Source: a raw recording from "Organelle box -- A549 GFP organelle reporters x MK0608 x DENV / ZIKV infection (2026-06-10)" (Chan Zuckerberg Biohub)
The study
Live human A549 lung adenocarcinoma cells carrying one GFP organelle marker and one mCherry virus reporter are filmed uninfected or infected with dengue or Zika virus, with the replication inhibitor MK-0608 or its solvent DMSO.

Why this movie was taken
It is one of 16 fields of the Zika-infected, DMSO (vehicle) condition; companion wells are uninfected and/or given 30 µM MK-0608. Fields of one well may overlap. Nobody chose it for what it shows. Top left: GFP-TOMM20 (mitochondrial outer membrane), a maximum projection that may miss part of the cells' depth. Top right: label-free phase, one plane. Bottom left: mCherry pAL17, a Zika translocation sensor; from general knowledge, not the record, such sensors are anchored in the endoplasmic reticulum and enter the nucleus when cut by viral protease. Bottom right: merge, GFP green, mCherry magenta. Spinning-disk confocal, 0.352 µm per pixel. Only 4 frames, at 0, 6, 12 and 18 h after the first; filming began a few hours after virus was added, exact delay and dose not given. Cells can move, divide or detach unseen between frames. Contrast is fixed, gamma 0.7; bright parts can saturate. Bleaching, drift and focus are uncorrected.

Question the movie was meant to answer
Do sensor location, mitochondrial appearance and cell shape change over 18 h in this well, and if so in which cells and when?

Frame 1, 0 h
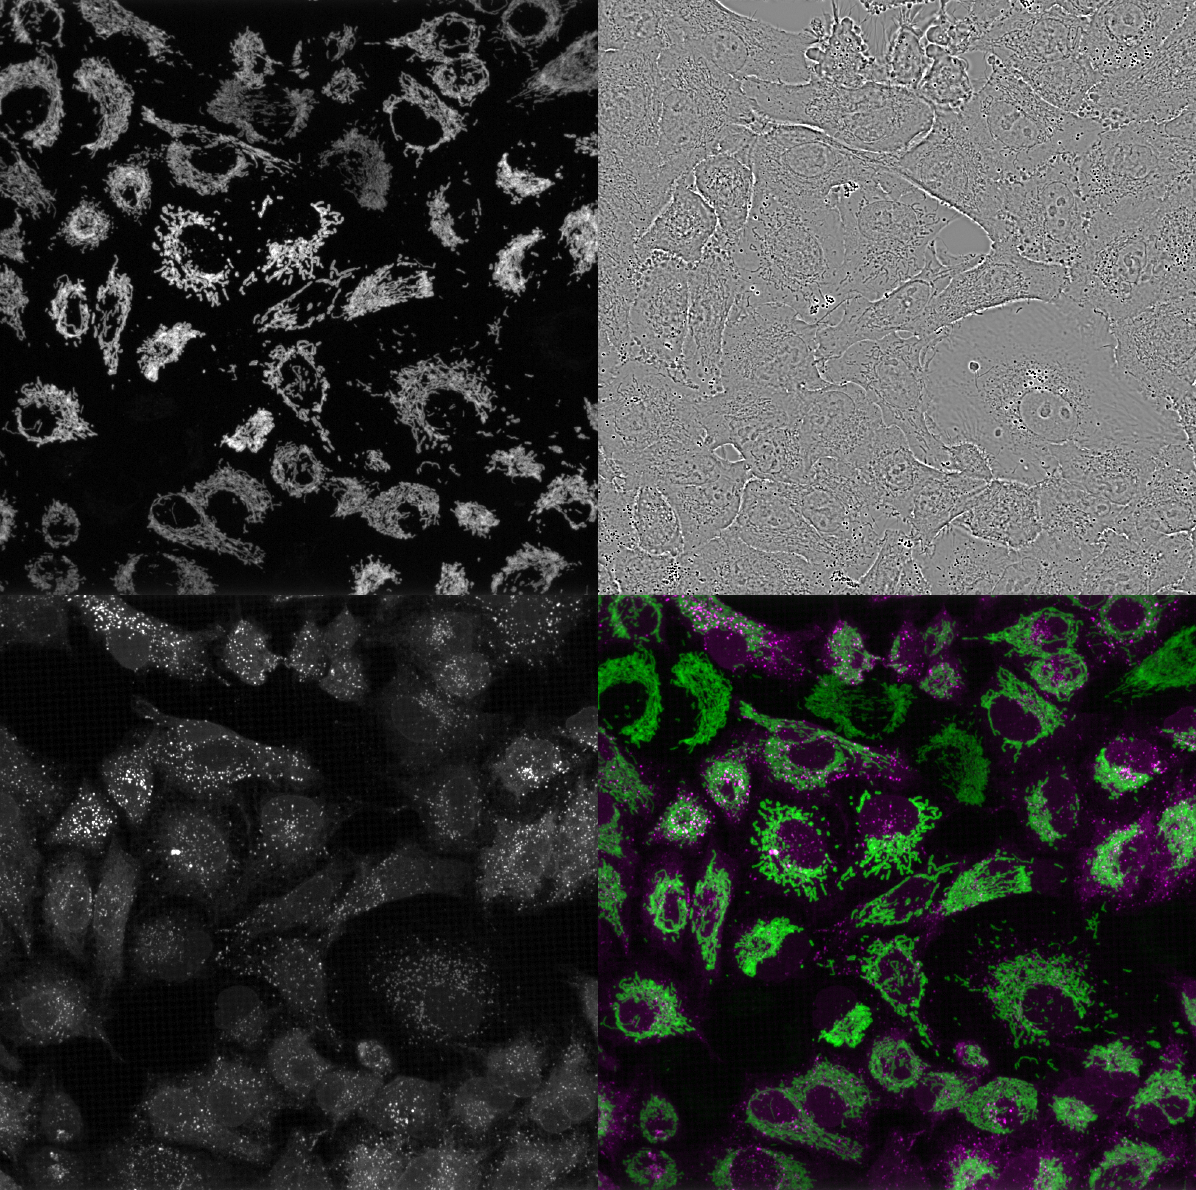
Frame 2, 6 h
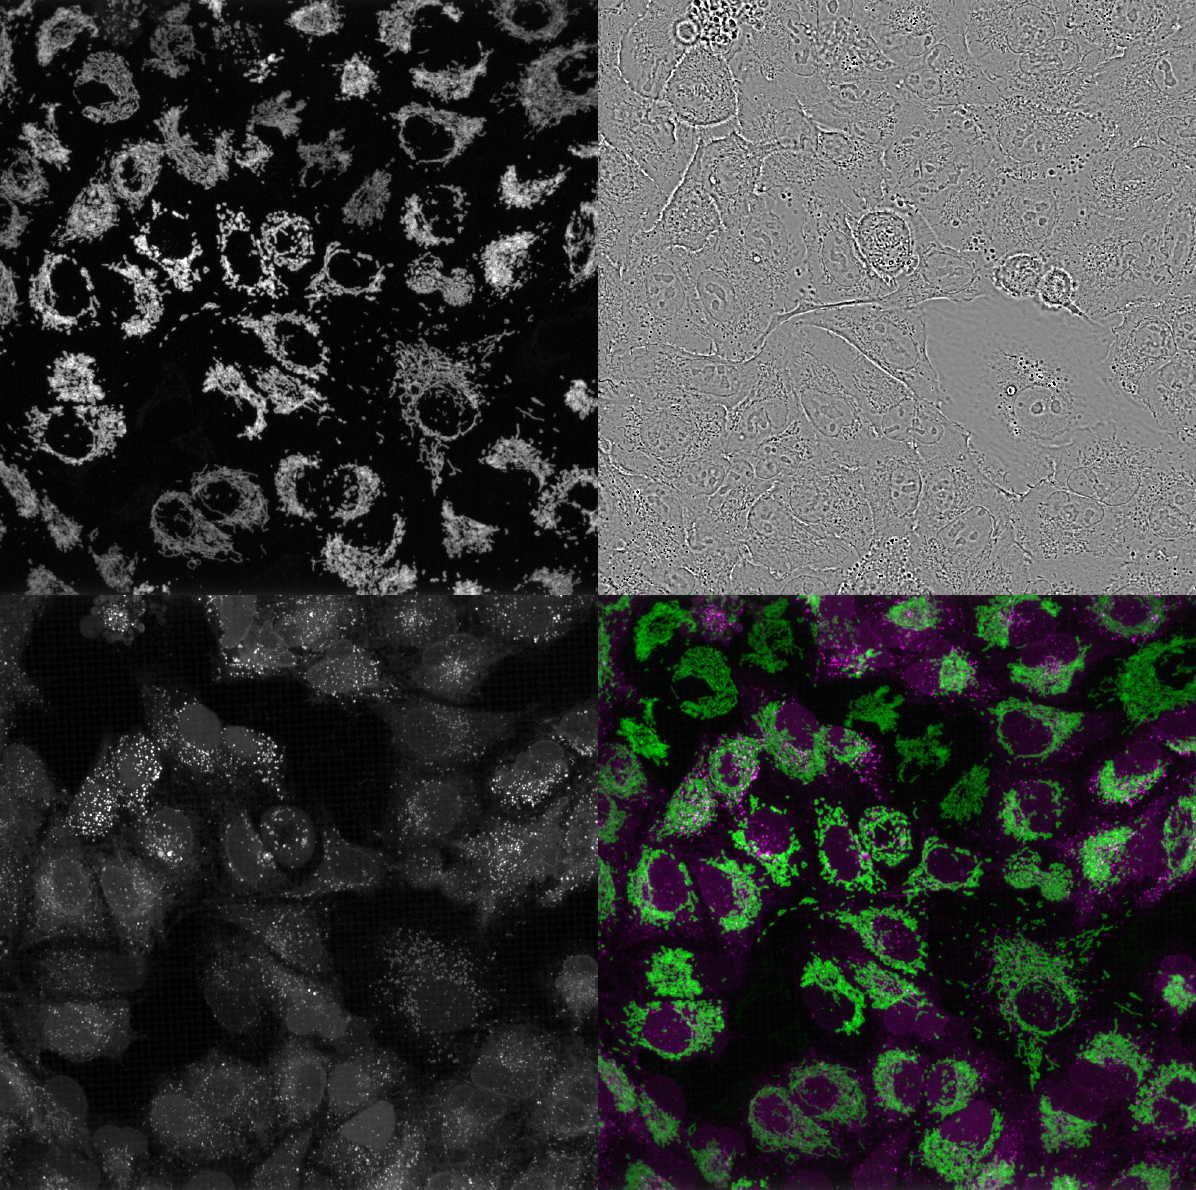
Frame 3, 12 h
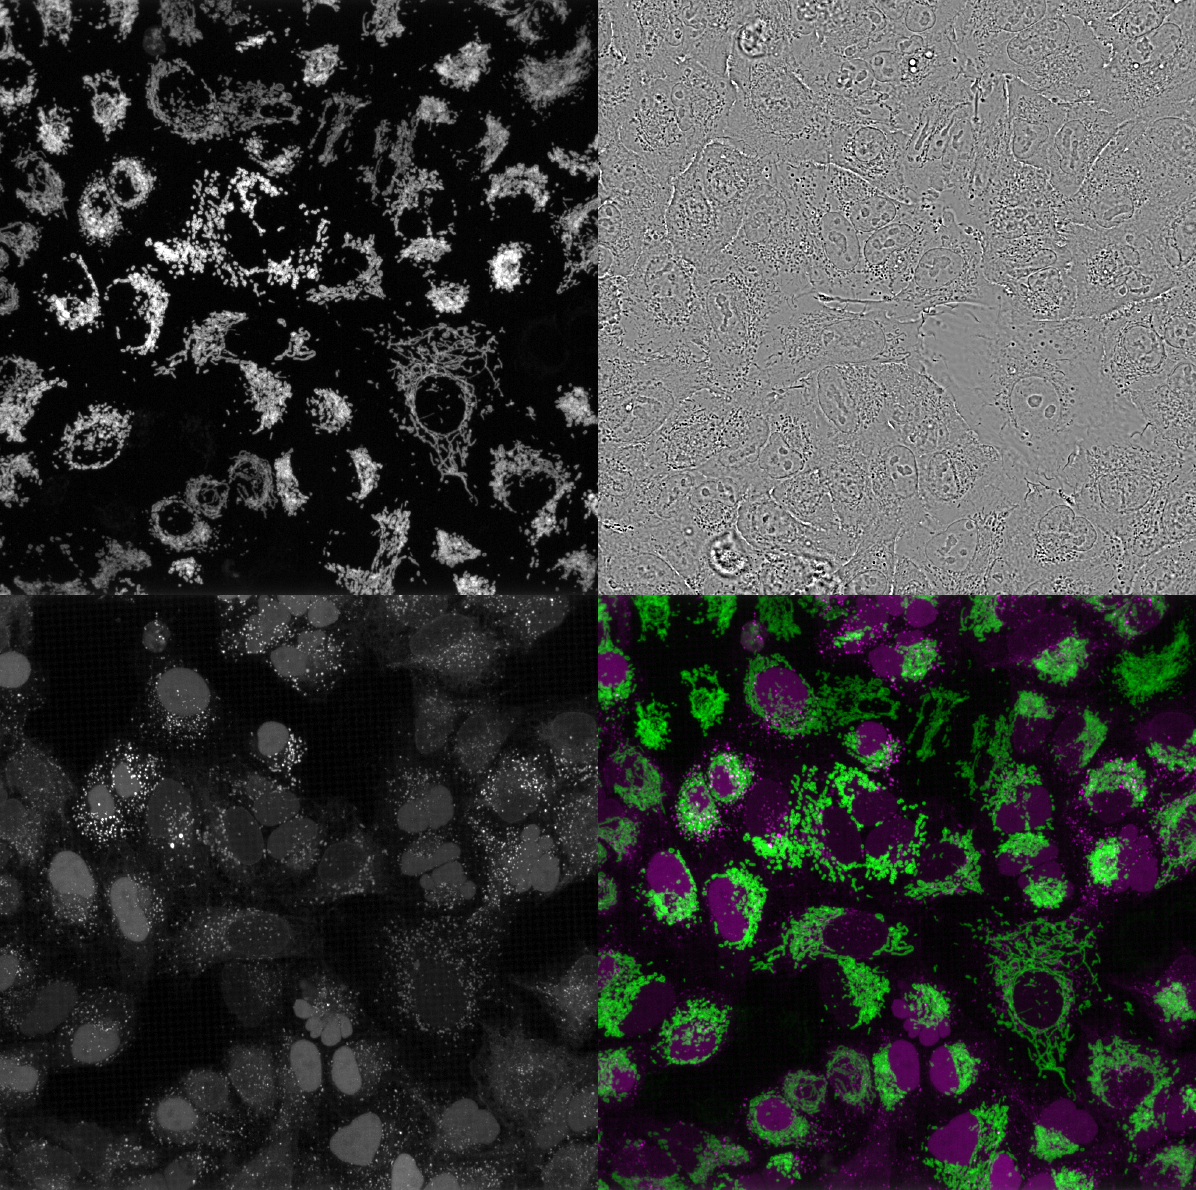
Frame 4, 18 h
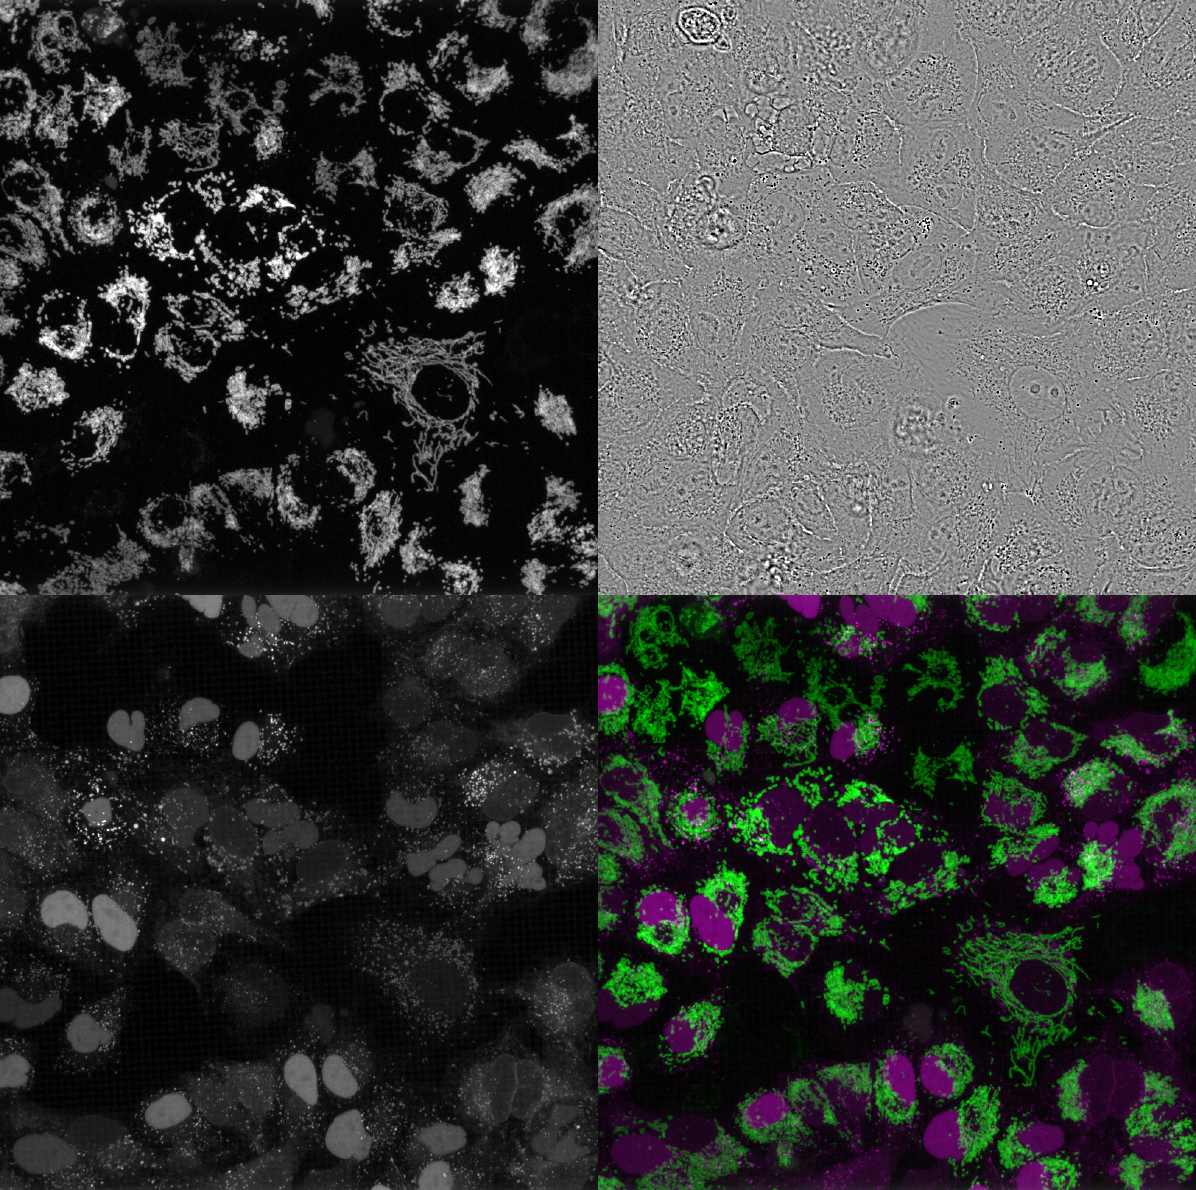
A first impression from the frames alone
Petal-like nuclei ringed around a compact mitochondrial mass. Frames: at 12 h these cells carry cleaved-sensor mCherry in several rounded lobes, and TOMM20 is gathered into a compact ball in or beside the gap between them. The arrangement persists to the right of centre at 18 h. Knowledge: Zika gathers ER replication membranes beside the nucleus and rearranges microtubules, and it is also reported to disturb centrosomes and spindles. Inference: a juxtanuclear hub of viral membrane, centrosome and mitochondria could push or pull the nucleus into a rosette. Alternatively, a cell leaving a faulty mitosis may have re-formed its nucleus in pieces around the centrosome. The right-hand site lies where probable daughters were seen at 6 h, which favours the mitotic route there. Infection around the time of division may therefore give a different nuclear outcome from infection in interphase. Overlapping nuclei of neighbouring cells could look similar.

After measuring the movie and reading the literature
Infected nuclei grow lobes around a mitochondrial cluster
In a Zika-infected well, some lung-cell nuclei become lobed like petals with mitochondria packed in the hollow; in 8 of 12 nuclei that could be followed the nucleus was smooth or only folded, in an unrounded cell, one frame (6 h) earlier or had been a smooth daughter nucleus first, but virus as the cause is untested.

Limits first. Whether infection raises the frequency of lobed nuclei could not be tested: segmentation failed, uninfected nuclei are faint, and each condition is one well. The drug-treated field speaks against a simple replication-dependent effect, since it has a scalloped nucleus at 0 h and several at 18 h. Virus, centrosome and chromatin are not labelled.

What is seen. Several cells with cleaved sensor have nuclei split into rounded lobes with a compact mitochondrial mass in the hollow. The reader's right-hand site contains a pair of small cells that were round at 6 h and a separate cell that makes the clearest rosette, about six lobes at 18 h. In chosen, hand-seeded nuclei, median solidity is 0.83 when lobed against 0.96 when oval, and the hollow faces the mitochondria in 13 of 14 against 8 of 14 (14 of 18 if four merged outlines are kept). GFP is a maximum projection, so depth within the hollow is unknown. Lobed nuclei are not the brightest in sensor.

Histories. I followed 21 lobed nuclei backwards in three fields of the well; 12 were traceable. Eight had a smooth or only folded nucleus in an unrounded cell one frame before lobing: four single cells and two pairs, though two of the single cells were already folded or bilobed. In one pair the parent is round, in or near mitosis, at 6 h, the daughters' nuclei are smooth at 12 h and lobed at 18 h. The other four nuclei, two pairs, were small round cells and then lobed. Thus lobing often follows a smooth stage, which argues against failed nuclear re-formation as the sole route, while that route stays open for two of the eight events. Six-hour gaps and pairing by position keep this provisional. The lower rosette was gone by 18 h and may have been dying.

Controls. I recognised no sharp rosette in two uninfected fields, with a few ambiguous outlines. Dim lobed nuclei in C5_12 at 6 h could be recognised with the same processing, so the absence carries some weight, but it is unblinded.

Known work. The nearest paper opened reports a Zika viroplasm with centrosome beside a bean-shaped nucleus; another films viral ER converging beside the nucleus. What may be new is the multi-petal form with mitochondria in the hollow and its live timing relative to division. I did not find it in eight searches. The record has no paper. I commit to gradual lobing round a juxtanuclear hub at about 50%; its viral nature and force are inferred.

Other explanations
1. Faulty nuclear re-formation at mitosis, about 20% as main cause. For: 4/12 nuclei (2 of 8 events) go from small round pairs to lobed in one interval. Against: 4 nuclei in 2 pairs were smooth after the probable or observed division and lobed later, and 4 single cells were not rounded beforehand. Six-hour gaps could hide a slow or second division; pairing is by position. A division-linked defect that appears late is not excluded.
2. Ordinary A549 nuclear irregularity, crowding or a pre-existing lobed clone, about 20%. For: scalloped nuclei at 0 h in D5_3 with drug; ambiguous outlines in uninfected field 03. Against: no sharp rosette recognised in two uninfected fields, while dim lobed nuclei in C5_12 at 6 h were recognisable with the same contrast processing, so faintness alone may not hide them. This is one positive control by eye.
3. Dying cells, about 5% overall, but likely enough for the lower rosette, gone by 18 h. Against generally: C5_12 lobed cells last from 6 to 18 h.
4. Overlap or projection, about 5%. Neighbouring nuclei do overlap at the right-hand pair. Against: necks join lobes, and arrangements persist between frames.

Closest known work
Nearest, PMC8699624 (opened at matching passages): Zika in SNB19 cells forms a compact toroidal viroplasm by 24 h, with centrosome and Golgi organising centres, and the nucleus is typically distorted into a concave bean-like shape. Same: juxtanuclear hub in a nuclear hollow. Different: fixed cells, one concavity, and no mitochondria or before/after history in the passages read; it says the few mitoses seen looked normal. Left as possibly new: several petals, mitochondria in the hollow, and timing relative to division in live cells.
PMC10754076 (opened at matching passages): live convergence of Zika ER clusters beside the nucleus, insensitive to nocodazole; no lobing in passages read.
PMC5303270 (opened): extra centriolar foci and spindle misplacement (abstract); search for nuclei, lobed and micronuclei found no match.
PMC10766649 (opened at matching passages): SUN2 links cytoskeleton and nucleus and supports replication organelles; nothing on lobed nuclei in passages read.
Not opened: PMC5180086 (mitotic abnormalities in infected neural progenitors); PMC11647624 (vimentin at hollows of misshapen nuclei in uninfected cancer cells); PMC8019731 (microtubules and dynein in neutrophil hypersegmentation).

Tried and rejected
Whole-field solidity counts: outlines follow cytoplasm and merge neighbours; low solidity is as common in uninfected fields for that reason, so they neither support nor refute. Four merged outlines in a check dropped. Contrast-equalised uninfected and drug fields: improved legibility but not enough for a count. Treating the right-hand site as one cell: rejected. Using D5_3 as a clean negative: rejected. Nine of 21 history strips rejected as not traceable.
Could processing create it? GFP is a maximum projection, so mitochondria in the hollow may lie above or below the nucleus; how mCherry was projected is not stated, and a lobed outline could be a folded nucleus seen in projection. Gamma and fixed contrast change brightness but not the separated lobes. No averaging was used. The 6 h sampling limits histories, and my strips are an excerpt of chosen nuclei.

